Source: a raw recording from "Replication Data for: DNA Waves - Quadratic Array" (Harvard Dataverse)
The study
Cell-free polymer physics, with no cells or enzymes. Purified, fluorescently stained DNA in solution is pushed by pressure through a microfluidic channel holding a square array of fixed micropillars. DNA length (1 to about 166 kbp), concentration, buffer and pressure vary between recordings, to see how each affects the DNA solution in the array.

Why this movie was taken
It is one condition of a pressure series (10, 50, 100, 500 and 1500 mbar listed) with 5 kbp DNA at 422 ng/uL in 5x TE with beta-mercaptoethanol (inferred 3%). This one is at nominally 1500 mbar; when pressure was switched on or off is unknown. Single panel, widefield fluorescence, 10x, mid-array (inferred). Grey is DNA-bound dye (YOYO-1 per the paper); brightness roughly follows local DNA amount and illumination. Pillars (about 18 um pitch) and walls are dark. About 1.60 um/pixel (inferred). 225 consecutive raw frames, 21.0 ms apart, exposure 19 ms, 5.12 to 9.83 s of a 15 s recording. Fixed contrast, gamma 0.8; brightness is not comparable between movies. Single molecules are not resolved. Flow direction is not recorded, and fluid can pass several pillars between frames. The excerpt was not chosen for its content and may be uneventful.

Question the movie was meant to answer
At this DNA length, concentration and pressure, is the fluorescence between the pillars uniform and steady, or does it vary in space or time, and if so how?

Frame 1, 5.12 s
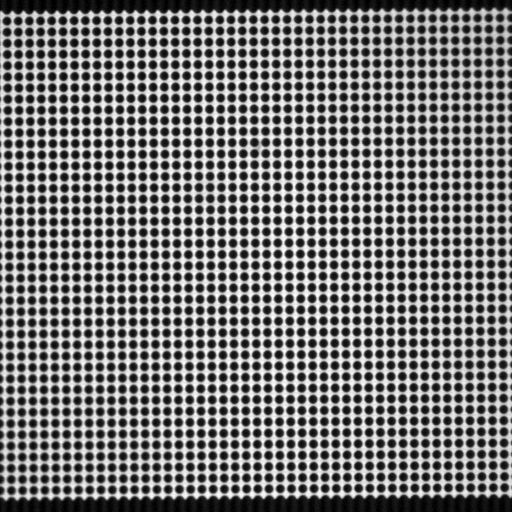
The system is a cell-free solution of purified 5 kbp DNA, made visible by its bound dye and driven by pressure through a square lattice of fixed pillars. Each molecule is about 1.7 µm long when stretched but coils to a few tenths of a micrometre at rest, far smaller than the gaps. At 422 ng/µL, I estimate the coils are around or modestly above overlap, so neighbours should interact but entangle little. Flow shears and stretches DNA between pillars, and thermal motion recoils it, probably within milliseconds for this length. If stretching outpaces recoil, elastic stress can build up. In related work, longer DNA in such arrays forms depleted zones and travelling waves of concentration (PMC10893274). This recording asks whether short DNA does so at nominally 1500 mbar, the highest pressure in the series.

The DNA now fills every gap from wall to wall, with no wave-like band. Around each pillar it is less even: the pockets between successive pillars along the channel are about 0.87 times as bright as the open centres, against 0.69 to 0.74 in the recordings at 100 mbar or below. Each opening is also about 3% brighter on one side along the channel. DNA gathering in the slow pockets could do this, but so could dye dimmed by aligned DNA, bent pillars or a change of focus. The faint mottling and broad shading recur in the slower recordings, so they are mostly optical. One dim smudge between two pillars is absent from the recordings at 100 mbar or below, so it is probably lodged material.

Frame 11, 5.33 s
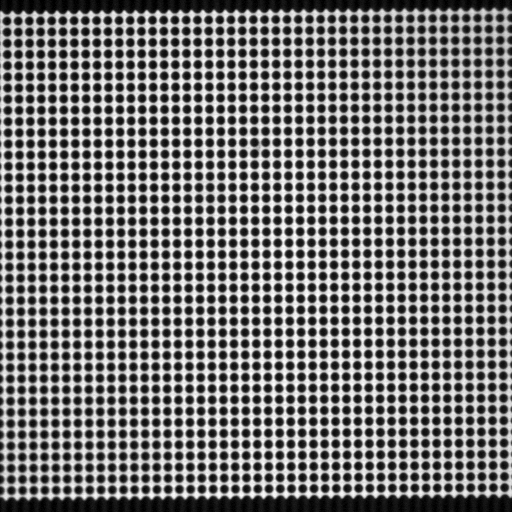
The DNA solution stays almost evenly spread through the array over these 0.2 s, with no wave or moving front appearing between the pillars. The whole field brightens by less than 0.1%, too little and too uniform to separate lamp drift from a change in the DNA. The pattern around each pillar, with relatively bright pockets between successive pillars, holds steady. Strong concentration waves fixed to the array, or slow enough to stay within a gap for an exposure, should have shown up, so the solution holds none. This fits short coils that entangle little, so that stress probably does not build up enough to push large amounts of DNA from some gaps into others. Evenly stained DNA would look much the same racing through or standing still over so short a time, and fast, weak fluctuations would blur out.

The dim smudge has not moved, which supports something stuck over DNA carried by the flow. The broad shading also stays put, as uneven illumination would.

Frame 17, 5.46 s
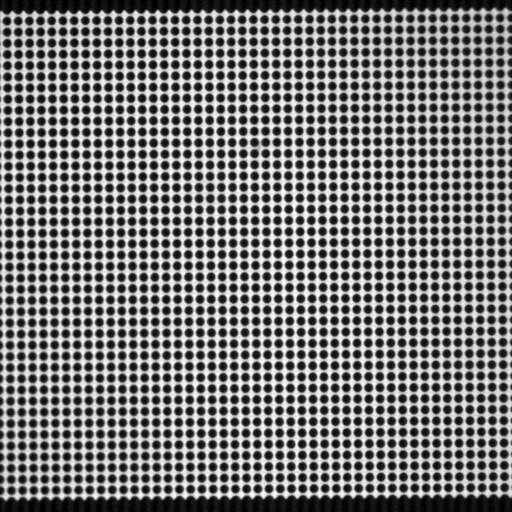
The DNA solution did not visibly change over this 0.13 s. The gaps stay evenly filled in every consecutive frame, no row of gaps brightens or fades by as much as 0.1%, and the bright pockets between successive pillars keep their contrast.

Diffusion alone probably doesn't explain the broad evenness. I estimate that 5 kbp coils diffuse at roughly 1 to 2 µm²/s, so they would wander less than a micrometre in this interval and need tens of seconds or more to spread across one pillar spacing. If the flow were sorting DNA into strongly rich and poor zones larger than a gap, diffusion would be too slow to erase them, though stirring by the flow could. More likely, strong zones are not being made, because the coils recoil quickly, or share too little stress with their neighbours, or both. Over so short a time, DNA at rest would look just as even.

The dim smudge remains beside its pillar, still consistent with something stuck.

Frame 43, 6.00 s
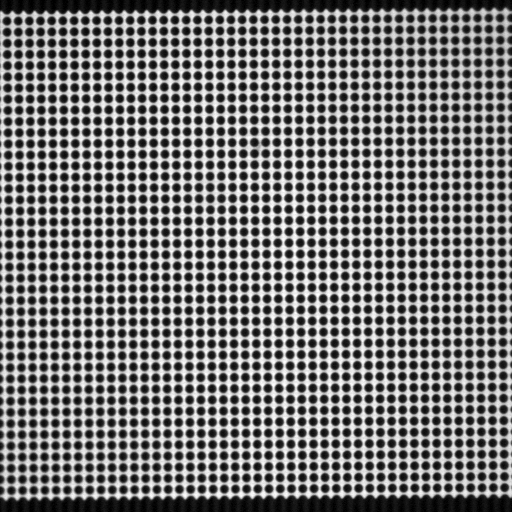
The DNA solution holds no wave over this 0.54 s, but its rows of gaps begin to part company. Several rows beside one side wall brighten by about 0.1%, while a single row in the interior fades by a similar amount, each along the whole visible channel. Flow carrying slightly richer or poorer DNA along its streamlines would draw out such lanes; a lamp would not pick out one row, and lanes like these are missing from the recordings at 100 mbar or below. The change is far too weak to see by eye.

The speed is probably high. A DNA streak in the 500 mbar recording travels at about 5.6 mm/s, so 10 mm/s or more is likely here. The solution would then pass a pillar in about 2 ms, close to my estimate of the recoil time, so coils might be partly stretched from pillar to pillar. Short length probably matters in a second way: few overlapping, barely entangled neighbours carry little shared elastic stress, so even stretched molecules may not drive a collective wave.

The dim smudge keeps its place. The gap next to it on one side is about 6% dimmer than in a slower recording, and the excess is gone within three gaps, so any wake is short.

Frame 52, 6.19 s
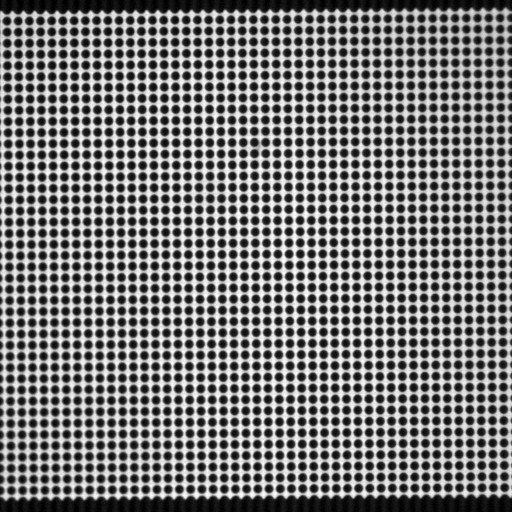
The DNA solution did not visibly change over this 0.19 s: the gaps stay evenly filled, no row of gaps changes by more than about 0.05%, and no wave forms or travels. The dim smudge stays put beside its pillar.

The continued evenness says most about broad structure. If the solution were moving at about 10 mm/s, as the slower recordings suggest, DNA would travel roughly 190 µm, or eleven pillar spacings, during one exposure. Bands carried along at that speed and narrower than this would smear out, but strong, broader ones should still show, and none do. So the short DNA is not organising into strong waves many pillars wide, as expected if its molecules share too little elastic stress to act together.

The steady brightness could mean that flow replaces bleached dye, but slow bleaching would look the same, so brightness alone says little about flow.

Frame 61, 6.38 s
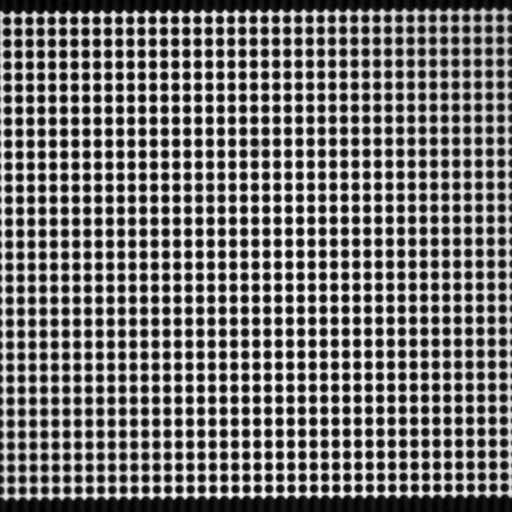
The DNA solution did not visibly change over this 0.19 s. The gaps stay evenly filled, with no row changing by more than about 0.06% and no wave travelling. The dim smudge and the faint mottling keep their places. The mottling also appears at lower pressures, so it belongs to the optics rather than the DNA.

The field spans about 46 pillars, or roughly 0.8 mm. At about 10 mm/s, inferred from the slower recordings, flow would replace all the DNA in view in about 0.08 s, so this interval would sample two refills, and the movie so far about fifteen. The same near-evenness would then be seen in successive batches of DNA, all of which had already passed through pillars upstream. In related arrays, long DNA needs about 50 rows of pillars before waves appear (PMC10893274). Repeated refills at a mid-array position weaken the idea that waves are just slow to build, and support short molecules sharing too little stress to make them.

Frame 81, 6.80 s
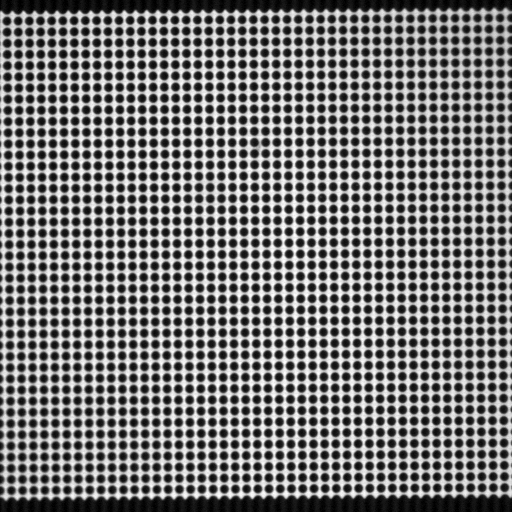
The DNA solution forms no wave over this 0.42 s, though the rows of gaps beside one wall gain another 0.1% at most while those elsewhere hold nearly level. So DNA arriving along those streamlines is probably becoming slightly richer. The dimmer shading toward one side stays in place and recurs at lower pressure, as uneven illumination would. The dim smudge remains beside its pillar.

The molecular crowding helps explain why short DNA might not organise. At 422 ng/µL, I estimate about 80 molecules per cubic micrometre, so each resting coil shares its volume with only around two. Such coils touch and slow one another, but firm entanglement in polymer solutions generally needs more overlap than this. Stretching one molecule therefore probably pulls little on its neighbours.

Each pixel would cover roughly 200 molecules per micrometre of channel depth, so the brightness averages a large population. That is why changes of a tenth of a percent can be followed along a whole row, although variations that cancel through the depth could still be hidden.

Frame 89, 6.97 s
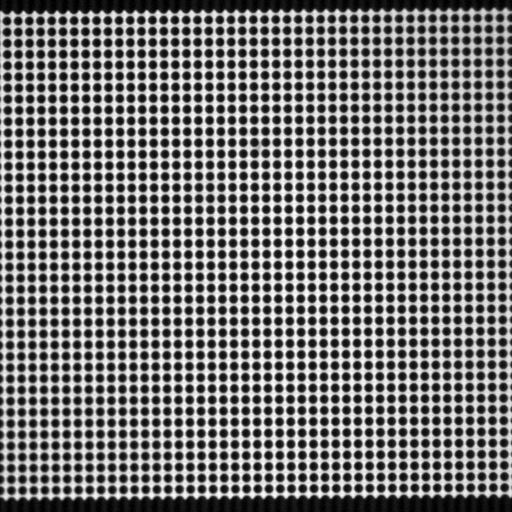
The DNA solution did not visibly change over this 0.17 s. The gaps stay evenly filled, no row changes by as much as 0.1%, and the dim smudge stays beside its pillar.

The stiffness of DNA suggests another reason why 5 kbp molecules might not organise. The double helix bends over roughly 100 nm segments, so each molecule has only about 17 of them. Going from a coil some 0.4 µm end to end to its full 1.7 µm is only about a fourfold stretch, and even then it spans a tenth of the pillar pitch. By the same estimate, 166 kbp DNA could stretch more than twentyfold and reach across about three pitches. Short molecules probably store and transmit too little tension to link neighbouring gaps.

Beta-mercaptoethanol generally slows bleaching, so steady brightness is weak evidence for flow; the slow, row-long changes seen earlier are stronger.

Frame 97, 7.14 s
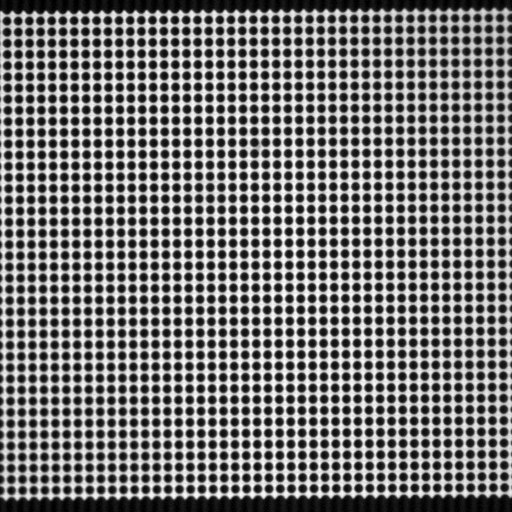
The DNA solution did not visibly change over this 0.17 s. The gaps stay evenly filled and no wave forms or travels; the one interior row that has been fading, with its neighbour, loses another 0.06% or so. The dim smudge stays beside its pillar.

The fluid's own inertia would not be expected to disturb this DNA. Even at 10 to 17 mm/s, a water-like liquid in gaps of about 4 µm would have a Reynolds number below about 0.1, so viscosity would damp any eddies. Unsteady patterns would therefore need stress from the polymer itself, and the lack of strong ones fits 5 kbp DNA supplying too little. The weak, lane-long changes need no instability: DNA fed in unevenly upstream would be drawn out the same way.

The buffer probably matters too. Salt in 5x TE should screen the DNA's charge beyond one or two nanometres, limiting long-range repulsion between coils and leaving overlap and flow as the main ways they affect each other. This movie cannot test that.

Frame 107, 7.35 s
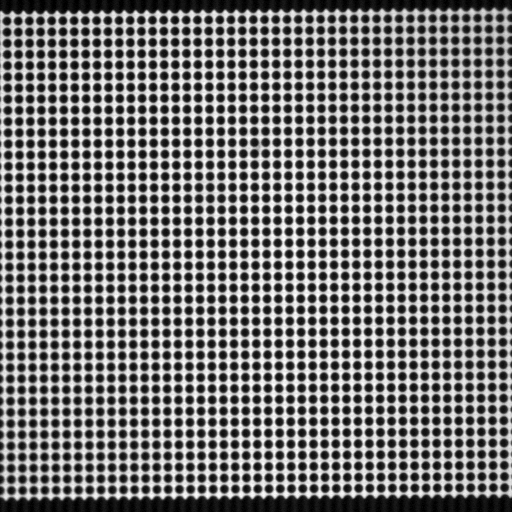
The DNA solution forms no wave over this 0.21 s, and no row of gaps changes by as much as 0.1%. The dim smudge stays beside its pillar.

The edges of the array offer another test. Polymers stretched by shear can drift away from solid surfaces in other channel flows, leaving a DNA-poor layer along them. Here the outer rows look full by eye, but relative to the rest of the field they are about 2 to 3% dimmer than at most lower pressures. Beside one wall this spans about five rows, and those are the rows that have been brightening. Weak depletion along the walls, partly refilling, would fit, but so would uneven supply upstream, or a small shift in illumination for the steady part. Short coils probably stretch too little to migrate far, and a layer of a micrometre or two would be lost in optical blur.

My lengths are for bare DNA: intercalated YOYO-1 lengthens the helix, by up to about a third at full staining (PMC3799460), which would still leave molecules far shorter than the pillar spacing.

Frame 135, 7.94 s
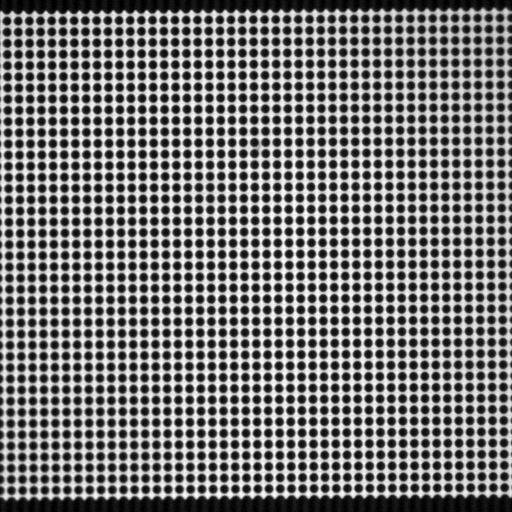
The DNA solution forms no wave over this 0.59 s, one of the longer intervals so far. Rows beside one wall gain up to 0.08% while the interior rows slip slightly, continuing the slow exchange of brightness between lanes. The dim smudge stays beside its pillar without growing.

The pillars also gather no narrow bright rims of DNA, as might appear if molecules were snagging on them. Long DNA can hook around obstacles, but a pillar here is about 45 µm around and a stretched 5 kbp molecule is only about 2 µm long, so it probably slips past. At this length, pillars should act mainly by shaping the flow. The relatively bright pockets between successive pillars fill the whole slow-moving space rather than outlining a surface, and they hold steady here, so they look more like an effect of the flow, or of pillars and focus under pressure, than like snagged DNA. A very thin coating would be lost in blur.

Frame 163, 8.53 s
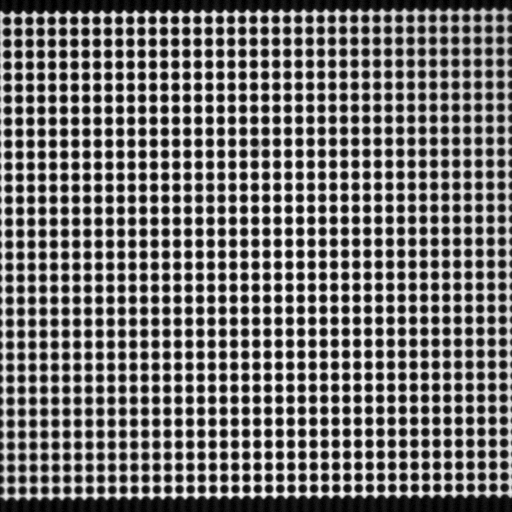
The DNA solution now redistributes slowly between lanes. Over this 0.59 s several rows beside one wall brighten by about 0.1%, and a band of interior rows fades by up to 0.1%, all along the visible channel. No wave forms or travels, and the dim smudge stays beside its pillar. Opposite changes in neighbouring bands cannot come from a lamp that lights both, so DNA carried along separate streamlines is the simplest reading.

What matters for elastic stress is recoil time multiplied by shear rate. I estimate a recoil of one or two milliseconds for dilute 5 kbp DNA, and at about 10 mm/s, inferred from slower recordings, the narrow gaps would shear it at several thousand per second. That product is several or more, enough to stretch and tumble the molecules, so fast recoil alone is a poor explanation for the lack of waves; weak stress shared among short molecules fits better. Recoil time in dilute DNA solutions is known to rise faster than length, so 166 kbp DNA would recoil roughly 200 to 300 times more slowly. Stretch is not measured here.

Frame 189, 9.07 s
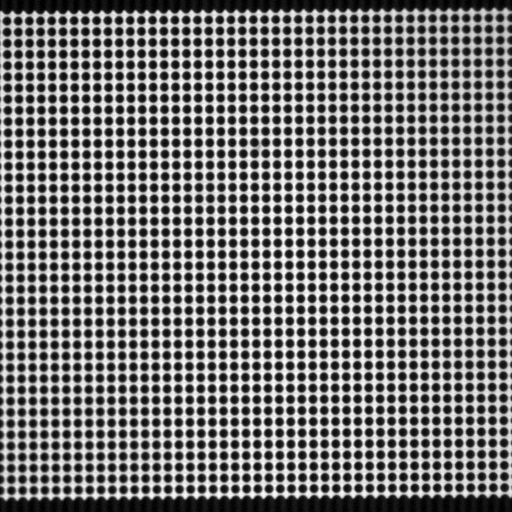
The DNA in a band of interior rows fades by about 0.1% over this 0.54 s, while the rows beside the wall pause. The fading rows change together along the whole visible channel, so the flow is probably delivering slightly poorer DNA on those streamlines. No wave forms or travels, and the dim smudge and broad shading keep their places.

A rough stress estimate supports weak elasticity. Treating each molecule as an independent spring, 80 per cubic micrometre give an elastic modulus near 0.3 Pa. Multiplied by a recoil time of one or two milliseconds, that adds about half of water's viscosity, so the solvent probably carries most of the stress in weak flow. By the same arithmetic, an equal mass of 166 kbp DNA would add several times water's viscosity even before entanglement, because its slower recoil outweighs having fewer molecules.

This movie measures no stress, and recoil in a crowded solution could be slower than the dilute estimate.

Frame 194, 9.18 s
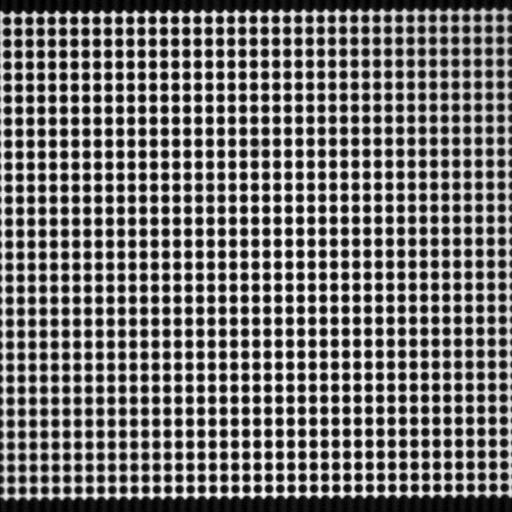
The DNA solution did not visibly change over this 0.11 s. The gaps stay evenly filled, no row shifts by more than about 0.06%, and the dim smudge stays beside its pillar.

The array's geometry may limit how much extra stretch higher pressure can give. Judging roughly from the frame, fluid squeezing from one pitch into the narrow gap would accelerate about fourfold, and a coil carried along without recoiling could lengthen by a similar factor. That is close to the full extension of 5 kbp DNA, so once the flow outruns recoil, more pressure would mainly raise tension rather than length. The same squeeze would leave a 166 kbp coil far from straight, probably with more stretch to accumulate over successive pillars.

This is only a geometric guess: molecules tumble and start in different shapes, and the movie does not measure stretch.

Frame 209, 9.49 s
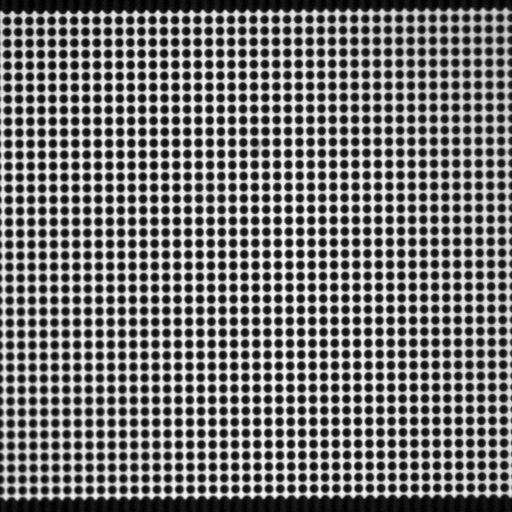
The DNA lanes keep drifting apart over this 0.31 s: rows beside one wall gain up to 0.1%, and interior rows lose up to 0.09%. No wave forms or travels, and the dim smudge is unchanged beside its pillar.

The earlier conclusion that elastic stress is weak applies only to gentle flow. At about 10 mm/s, stretched coils could carry stress along the flow comparable to the solvent's or larger. Their memory is hard to pin down. Passing one pillar pitch would take about 1.8 ms, similar to the one or two milliseconds of a dilute coil, so a fair part of the stress could survive to the next pillar. Scaling down from the 1.43 s used for 48.5 kbp DNA in related work (PMC10893274) gives tens of milliseconds, or a memory of many pillars. Even then the Deborah number, recoil time divided by passage time, would be only about 10 to 30. In an array of triangular pillars, waves in the longer DNA needed 100 or more (PMC10603618). Too little memory for waves is therefore plausible, though complete recovery between pillars is not. Stretch is not measured here.

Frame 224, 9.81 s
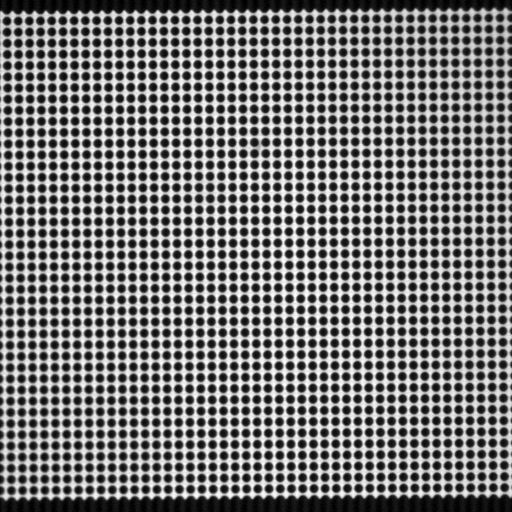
The DNA lanes end this 0.31 s still drifting: interior rows lose about 0.05% more and rows beside one wall gain a little. No wave forms or travels, and the dim smudge stays beside its pillar.

For the question asked, the DNA holds no strong pattern over the 4.7 s shown, but it is not perfectly uniform or steady. Rows beside one wall have brightened by up to 0.7% since the start and one interior row has faded by about 0.6%, each along the whole visible channel. At about 10 mm/s that would span nearly sixty refills of the field, so supply upstream, or slow migration between lanes, probably drives the drift. The pockets between successive pillars also stay brighter relative to the openings than at low pressure.

Short molecules with little stretch and little overlap probably cannot coordinate neighbouring gaps, though this movie does not separate those causes. Weaker pressures stretch the coils less but blur moving patterns less, so they are a useful check: at 100 mbar or below the rows show no such lane drift, while at 500 mbar one streak of about 2.5% runs along a row. A visible tracer would help measure speed here.

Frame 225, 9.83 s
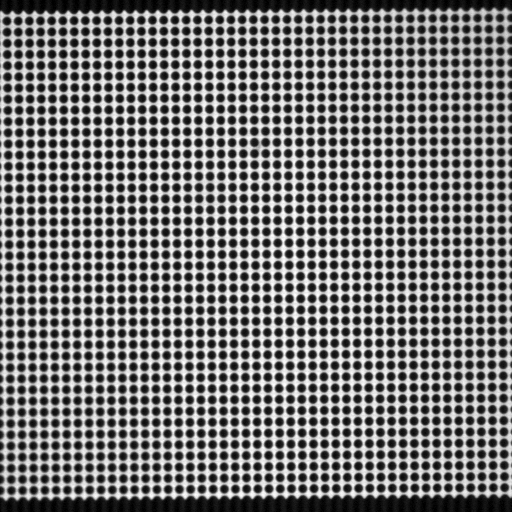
The DNA solution did not visibly change over this single 21 ms step, the finest this movie offers. At about 10 mm/s, DNA would move roughly 210 µm, or twelve pillar spacings, so a strong, broad band carried with it should reappear shifted by that much. None does: the gaps stay evenly filled and the dim smudge stays beside its pillar.

Over all the steps so far, though, a faint texture does move. What remains in one frame matches the next only when shifted one way along the channel, the same way that DNA moves in the slower recordings, and the match fades after a few frames. So the solution was flowing. The match is too weak and smeared to give a speed beyond several millimetres per second or more, which fits the roughly 7 to 17 mm/s expected by scaling the slower recordings with pressure. This does not separate short memory from weak overlap.

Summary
Purified 5 kbp DNA in this cell-free solution should coil to about 0.4 µm at rest and reach only about 2 µm when stretched, far less than the 18 µm pillar pitch. Flow between pillars would stretch the molecules, and thermal motion would recoil them within an estimated one or two milliseconds if dilute, perhaps tens of milliseconds if crowding slows them. Long, overlapping DNA can carry elastic stress from pillar to pillar and, in related work, organises into depleted zones and waves (PMC10893274). Here, the DNA filled the gaps with no wave or front at any time from 5.12 to 9.83 s. It was nonetheless flowing: a faint texture shifted one way along the channel from frame to frame, and whole rows of gaps slowly drifted in brightness, up to 0.7% brighter beside one wall and about 0.6% dimmer in one interior row. Short molecules probably overlap too little, stretch too little and remember too few pillars to coordinate neighbouring gaps. Stretch was not measured and speed only bounded, so this explanation is inferred.

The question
By eye the DNA fluorescence is uniform and steady. Measured closely, it varies weakly. In time, lanes parallel to the channel drift by less than 1% over seconds, mostly after about 8 s in the interior rows. In space, the pockets between successive pillars are about 0.87 times as bright as the open centres, against 0.69 to 0.74 at 100 mbar or below, and this contrast is constant. The movie answers the question well for strong or broad patterns: an added oblique wave of 1% with a 160 µm wavelength, or 0.3% with 400 µm, would have been detected. Narrow patterns moving fast would blur within the 19 ms exposure, and variations could cancel through the channel depth. Tracer beads or shorter exposures would give the speed, which scaling from the slower recordings puts at roughly 7 to 17 mm/s.

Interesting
First, the lane drift is shared by the whole visible length of the channel, follows the pillar rows and is missing at 100 mbar or below. I am confident that it is real and probably DNA carried by flow, but not whether uneven supply upstream or migration from the walls causes it. Imaging nearer the inlet, and with a dye that does not bind DNA, would help.

Second, the bright pockets and a 3% difference between the two sides of each opening are present here and weaker at 500 mbar. DNA may collect in the slow pockets, aligned DNA may dim its dye in the fast lanes, or pressure may bend pillars or shift focus. I cannot choose between them. Polarised imaging at higher magnification, with free dye as a control, would.

Third, the dim smudge holds its place for 4.7 s, about 16% dimmer than its neighbours, with the next gap on the downstream side dimmed by about 6%. It is absent at 100 mbar or below, and a fainter mark with a bright spot sits at the same place at 500 mbar. It is therefore probably lodged material rather than a moulded defect. Brightfield imaging, then flushing with buffer or DNase, would show what it is.

